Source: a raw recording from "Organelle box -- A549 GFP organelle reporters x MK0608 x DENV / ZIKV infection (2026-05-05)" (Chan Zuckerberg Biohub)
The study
Live A549 human lung adenocarcinoma cells carry one GFP organelle marker and one mCherry virus reporter, with or without dengue or Zika virus, and with MK-0608 (an inhibitor of viral genome replication) or its solvent DMSO. The collection pairs drug and infection arms so that organelles and reporters can be compared.

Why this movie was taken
It is one field of the uninfected, drug-treated arm (MK-0608, 30 µM), one of 16 fields in this well, which may overlap and are not independent replicates. Top left: GFP-TOMM20, mitochondrial outer membrane (maximum projection, perhaps not the full cell depth). Top right: label-free phase, one plane. Bottom left: mCherry pAL17, a ZIKV translocation sensor; from general knowledge, such sensors are anchored in the endoplasmic reticulum and enter the nucleus when cut by viral protease. Bottom right: merge, GFP green, mCherry magenta. Four frames, at 0, 6, 12 and 18 h after the first; cells can move, divide or detach unseen between them. 0.353 µm per pixel. Fluorescence is reduced in size, with gamma 0.7 and fixed contrast; bright parts can saturate. Bleaching, drift and focus are uncorrected. The time of drug addition is not stated.

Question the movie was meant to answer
In uninfected cells given MK-0608, do the mitochondria, the sensor's distribution, or cell number and shape change over 18 h, and if so how?

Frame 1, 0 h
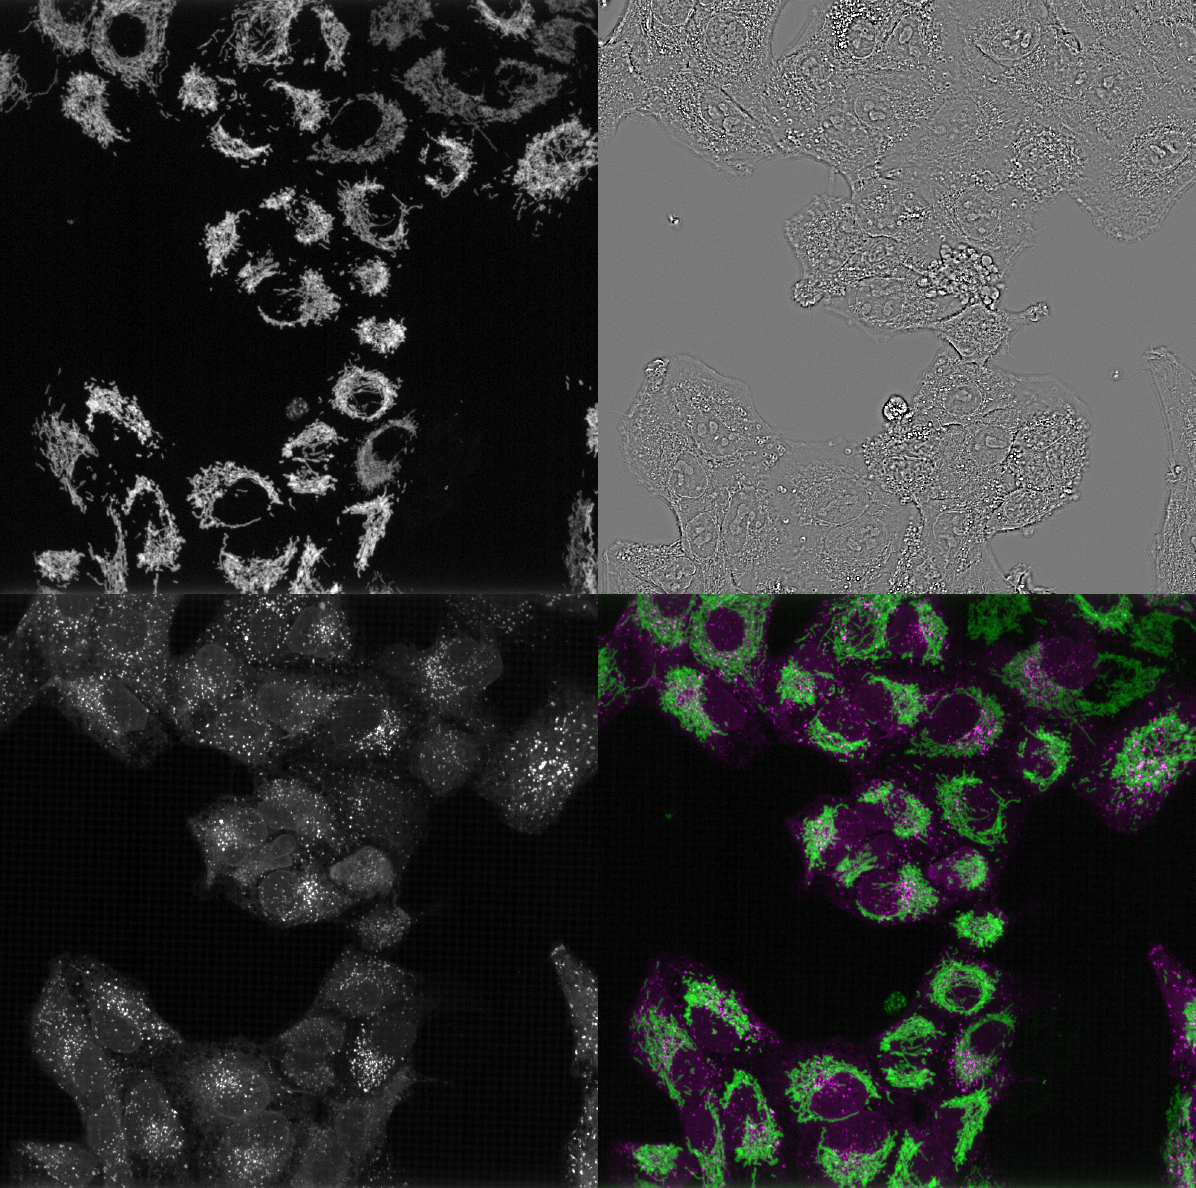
These are A549 lung epithelial cells growing as spread, adherent islands with open substrate between them. Their mitochondria continually fuse, divide and travel along microtubules; GFP-TOMM20, part of the outer-membrane import machinery, reports their shape and position but not their respiration. The mCherry sensor should stay tethered to the ER until viral protease cuts it. With no virus present, this arm asks what drug and culture alone do. MK-0608 is a nucleoside analogue aimed at the viral RNA polymerase, but related 2'-C-methyl nucleotides are also substrates of human mitochondrial RNA polymerase in vitro [PMC3499576], so mitochondria are a sensible place to look for side effects.

Most cells now look healthy: they are flat, with visible nuclei and nucleoli, and their mitochondria form dense filamentous networks around or to one side of the nucleus, with short separate pieces at the edges. TOMM20 brightness varies between cells, probably reflecting expression. The sensor is dim and diffuse and traces a thin rim round many nuclei, as an ER protein would because the nuclear envelope is continuous with the ER; bright puncta often cluster beside nuclei and may be lysosomes or aggregates. Some nuclei are as bright as their cytoplasm or slightly brighter, so nuclear signal here is background, not evidence of viral cleavage. A small refractile body with weak TOMM20 is probably a dead or dying cell. One cell of the central island is covered or filled by round blebs or vesicles, but it still holds a mitochondrial network and evenly spread sensor, so it is not clearly dying. Because drug timing is unknown, this may not be an untreated baseline.

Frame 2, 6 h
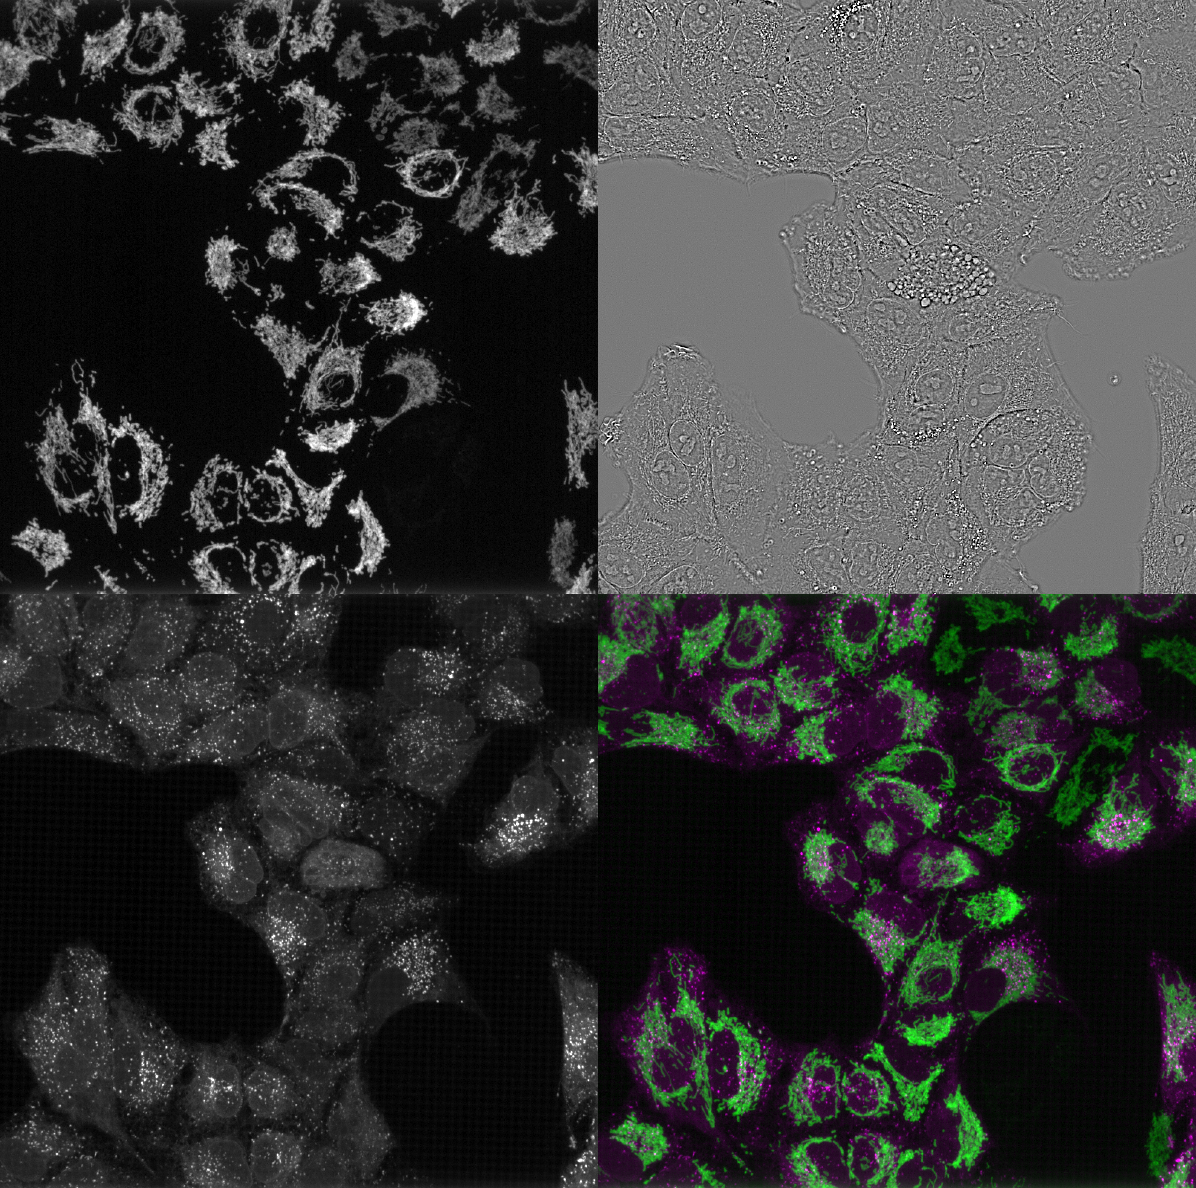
The epithelium keeps growing and rearranging rather than failing. The neck between the central and lower islands widens from under 30 µm to about 70 µm, as cells probably spread and migrate along one another, and the upper island also extends, so the free substrate shrinks. In the lower group, two large neighbouring cells have each been replaced by two smaller cells lying side by side, with mitochondria curving round each nucleus. Two neighbouring pairs make unseen divisions the likelier reading, though migration is possible.

Mitochondria remain filamentous, without widespread fragmentation or swelling, so there is no visible sign of mitochondrial toxicity; respiration and mtDNA transcription are untested. The sensor stays diffuse and punctate, with no general shift into nuclei.

The refractile body is gone, probably detached. The blebbed cell of the central island persists: its round blebs or vesicles still cover it, while it keeps a mitochondrial network and smooth, whole-cell sensor signal and has a larger outline. It is therefore probably a living cell with surface blebs or vacuoles, although overlying debris is not excluded. Lower-right cells nearly dark in both reporters look intact in phase, so they probably express little.

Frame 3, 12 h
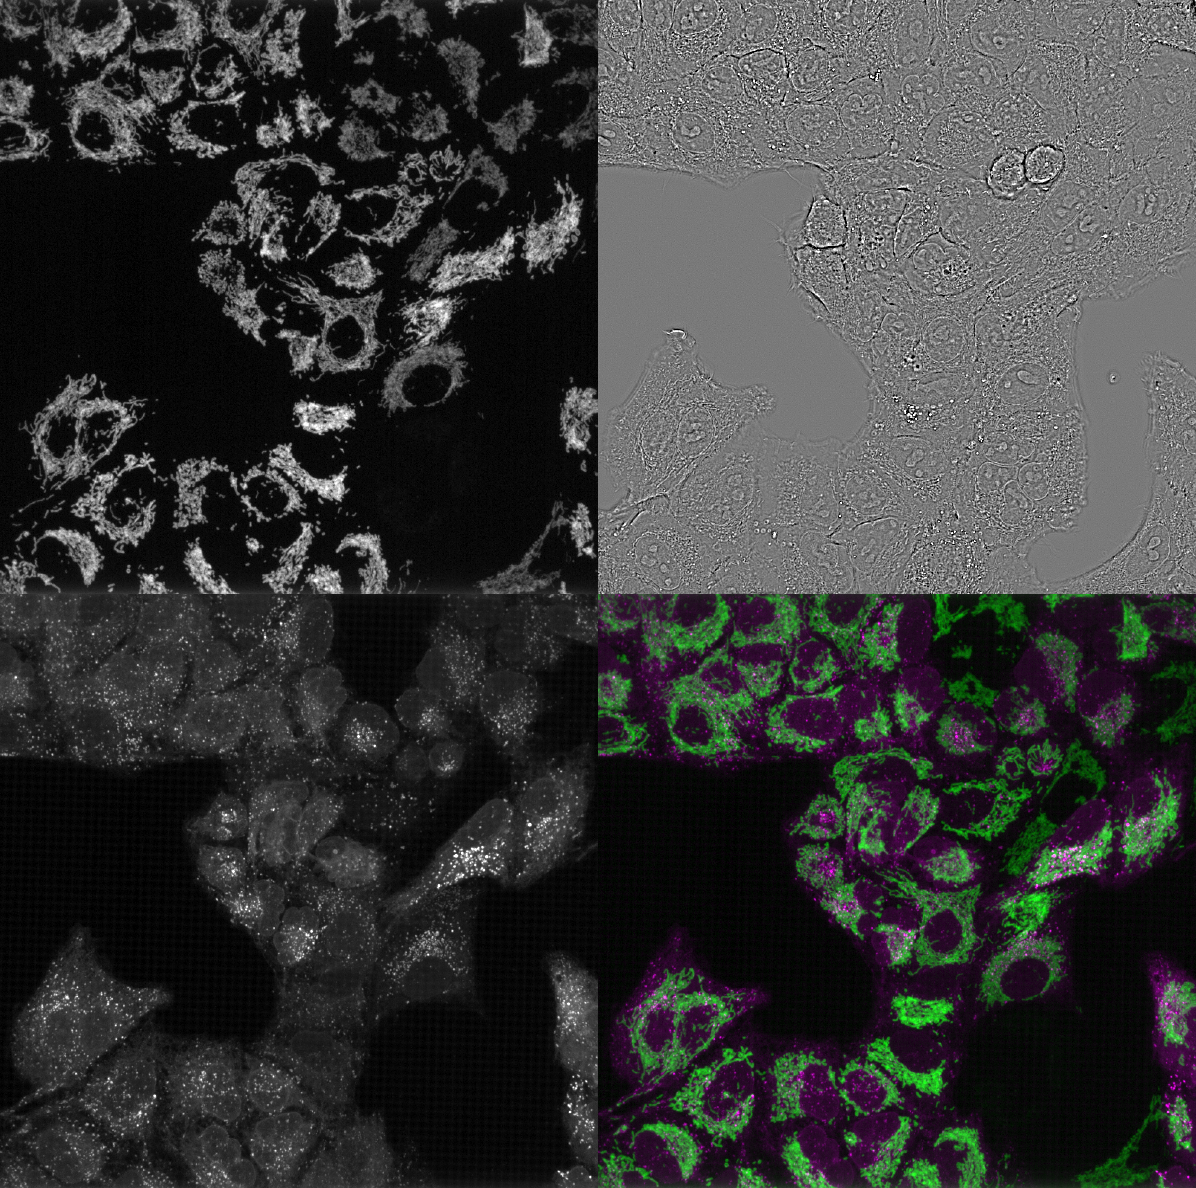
The epithelium is still proliferating under MK-0608. Two small, rounded, refractile cells lie pressed together where a single cell with a ring-shaped mitochondrial network sat at 6 h, almost certainly daughters at late division or early respreading. Both carry filamentous mitochondria, so both inherited that organelle, whereas bright sensor puncta are concentrated in one of them. Two compact cells at the left edge of the central island, where one larger cell with a two-lobed nucleus had been, are probably another, earlier division. Cells have also closed the notch between the central island and the upper right, making a continuous sheet, while a lower-left cell pushes out a new pointed protrusion.

Mitochondria remain networked. Some cells, including probable daughters, show shorter, more granular pieces, but the field as a whole is no more fragmented than at 6 h, so this looks like normal cell-to-cell difference rather than a wave of fission. The sensor shows no general nuclear shift.

The blebbed cell of the central island has lost most of its blebs. A cell with the same smooth sensor signal and a mitochondrial network sits there, now with a distinct nucleus and only a small cluster of dark granules. Retracted blebs or resolved vacuoles explain this better than debris washing off, because the cell's own form changed too. Two nearby cells hold similar small clusters of round vesicles.

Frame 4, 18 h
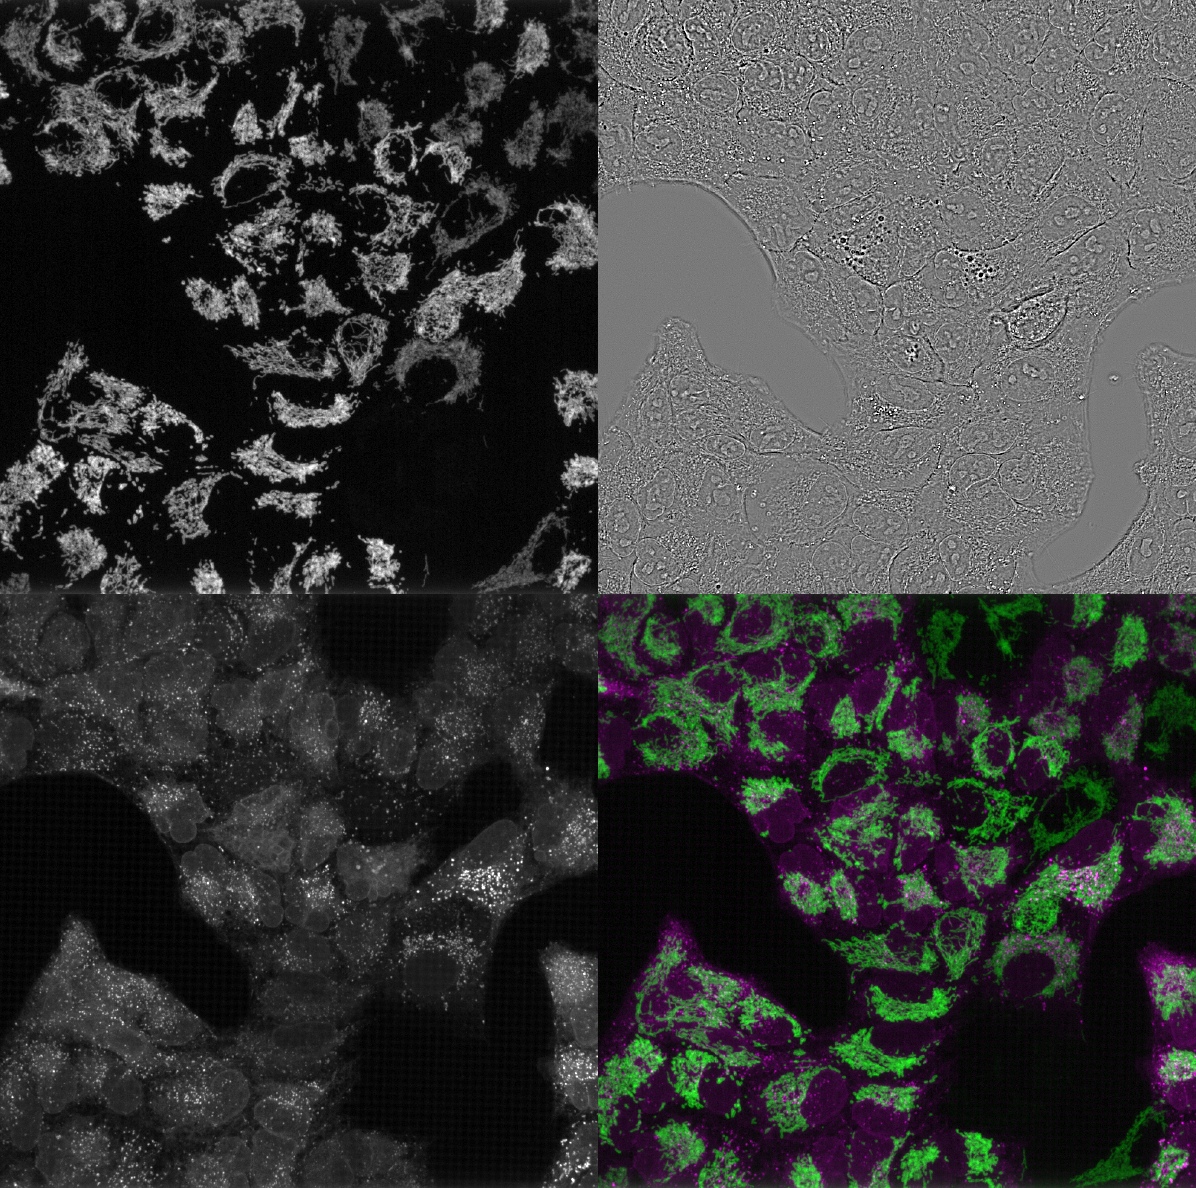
The two daughters seen at 12 h have probably finished respreading: flat cells now occupy their site, with mitochondrial networks arching around the nuclei, which supports the division reading. The lower-left cells have advanced along the central sheet, and the open space between them has shrunk by about a third, from about 5,400 to 3,700 µm². The free margin of the upper and central sheet stays smooth and concave, as it was in earlier frames, probably because actomyosin tension runs along it.

Mitochondria still form branched filaments, often gathered on one side of the nucleus, and the field shows no rise in short pieces, so progressive fragmentation is unlikely. One cell in the right-central sheet, flat at 12 h with the same strong TOMM20 signal, has become compact and refractile over a dense network; it may be rounding for mitosis or being squeezed by neighbours.

The clusters of round, dark vesicles that were small at 12 h are now more conspicuous in several central cells, one of them probably the formerly blebbed cell. They are possibly lipid droplets or vacuoles, and the cells stay attached. The sensor remains diffuse and punctate, without general nuclear entry. Over 18 h these cells divide and spread without obvious toxicity, but only the DMSO arm can show whether MK-0608 slows growth or causes the vesicles.

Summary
A549 cells keep their epithelium growing by dividing, spreading and migrating while staying attached to neighbours. At 0 h, flat cells form islands covering about 70% of the field. By 6 h they have broadened the narrow bridge between the central and lower islands, and two large lower cells have probably each divided. At 12 h a refractile pair occupies the place of a single cell, almost certainly sisters from a recent division, and both contain filamentous mitochondria. By 18 h flat cells fill that site, cells cover about 87% of the field, and smooth concave margins, present since 6 h, border the remaining gaps.

Mitochondria, probably arranged along microtubules as in other cultured cells, keep filamentous networks throughout. The sensor stays diffuse and punctate, as expected without viral protease; its rim round many nuclei fits ER tethering without proving it. Signs of death are slight: a refractile body at 0 h is gone by 6 h. The blebbed cell of 0–6 h was probably alive: a cell with the same smooth sensor signal remains there at 12 and 18 h, flatter and largely free of blebs.

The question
The movie answers the descriptive part fairly clearly but the drug effect only partly. Cell number visibly increases, from roughly 40 to roughly 70 cells counted by eye with edge cells included, and the sheet fills gaps. Division is best supported at 12 h; migration also contributes, so no division rate follows. Cells become more closely packed but mostly stay flat. Mitochondria show no general fragmentation, swelling or collapse: short pieces make up the same small share at 6, 12 and 18 h, slightly less than at 0 h. The sensor shows no general move into nuclei, whereas in a Zika-infected DMSO field many nuclei fill with it by 12 h, so the reporter could have shown one. Its puncta become finer and about a fifth fainter over 18 h, but they fade at least as much in two uninfected DMSO fields, so this is not specific to the drug. Those DMSO fields also gain cover at a similar pace (55 to 70% and 60 to 78%). A few fields from one well per condition and an unknown drug time cannot exclude modestly slower growth, earlier effects or impaired respiration.

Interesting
1. Round vesicles or blebs cover one central cell at 0–6 h, are mostly gone at 12 h, and small dark vesicles then become conspicuous in several central cells by 18 h. The early and late structures look different and may not be the same thing: surface blebs first, lipid droplets or vacuoles later. Uninfected DMSO fields show both a blebbed cell at 0–6 h that flattens by 12 h and vesicle-laden cells, so the drug is not needed. I am confident they change, but not of their identity. Membrane, lipid and lysosome dyes, imaged every few minutes with and without drug, would test this.

2. That same central cell carries smooth sensor signal across nucleus and cytoplasm at 0 and 6 h, with few bright puncta; by 12–18 h its nucleus is outlined and looks lobed. Thick, rounded cytoplasm may have hidden the nucleus, or the cell may have been in a prolonged or faulty mitosis with no nuclear envelope; cleavage without virus seems less likely because the nucleus is not brighter afterwards. Confidence is low. Confocal sections, a DNA dye, an ER marker and an uncleavable sensor would distinguish these.

3. A patch of lower-right cells stays nearly dark for TOMM20 through 18 h, and mostly for the sensor, while looking healthy in phase; elsewhere some cells have TOMM20 but almost no sensor. The two reporters therefore vary independently, in DMSO fields too, so drug is not the cause. The dark patch may be a clone with silenced or lost reporters; I am moderately confident. Lineage tracking, sorting and regrowth, and measuring transgene copies and transcripts would test this.

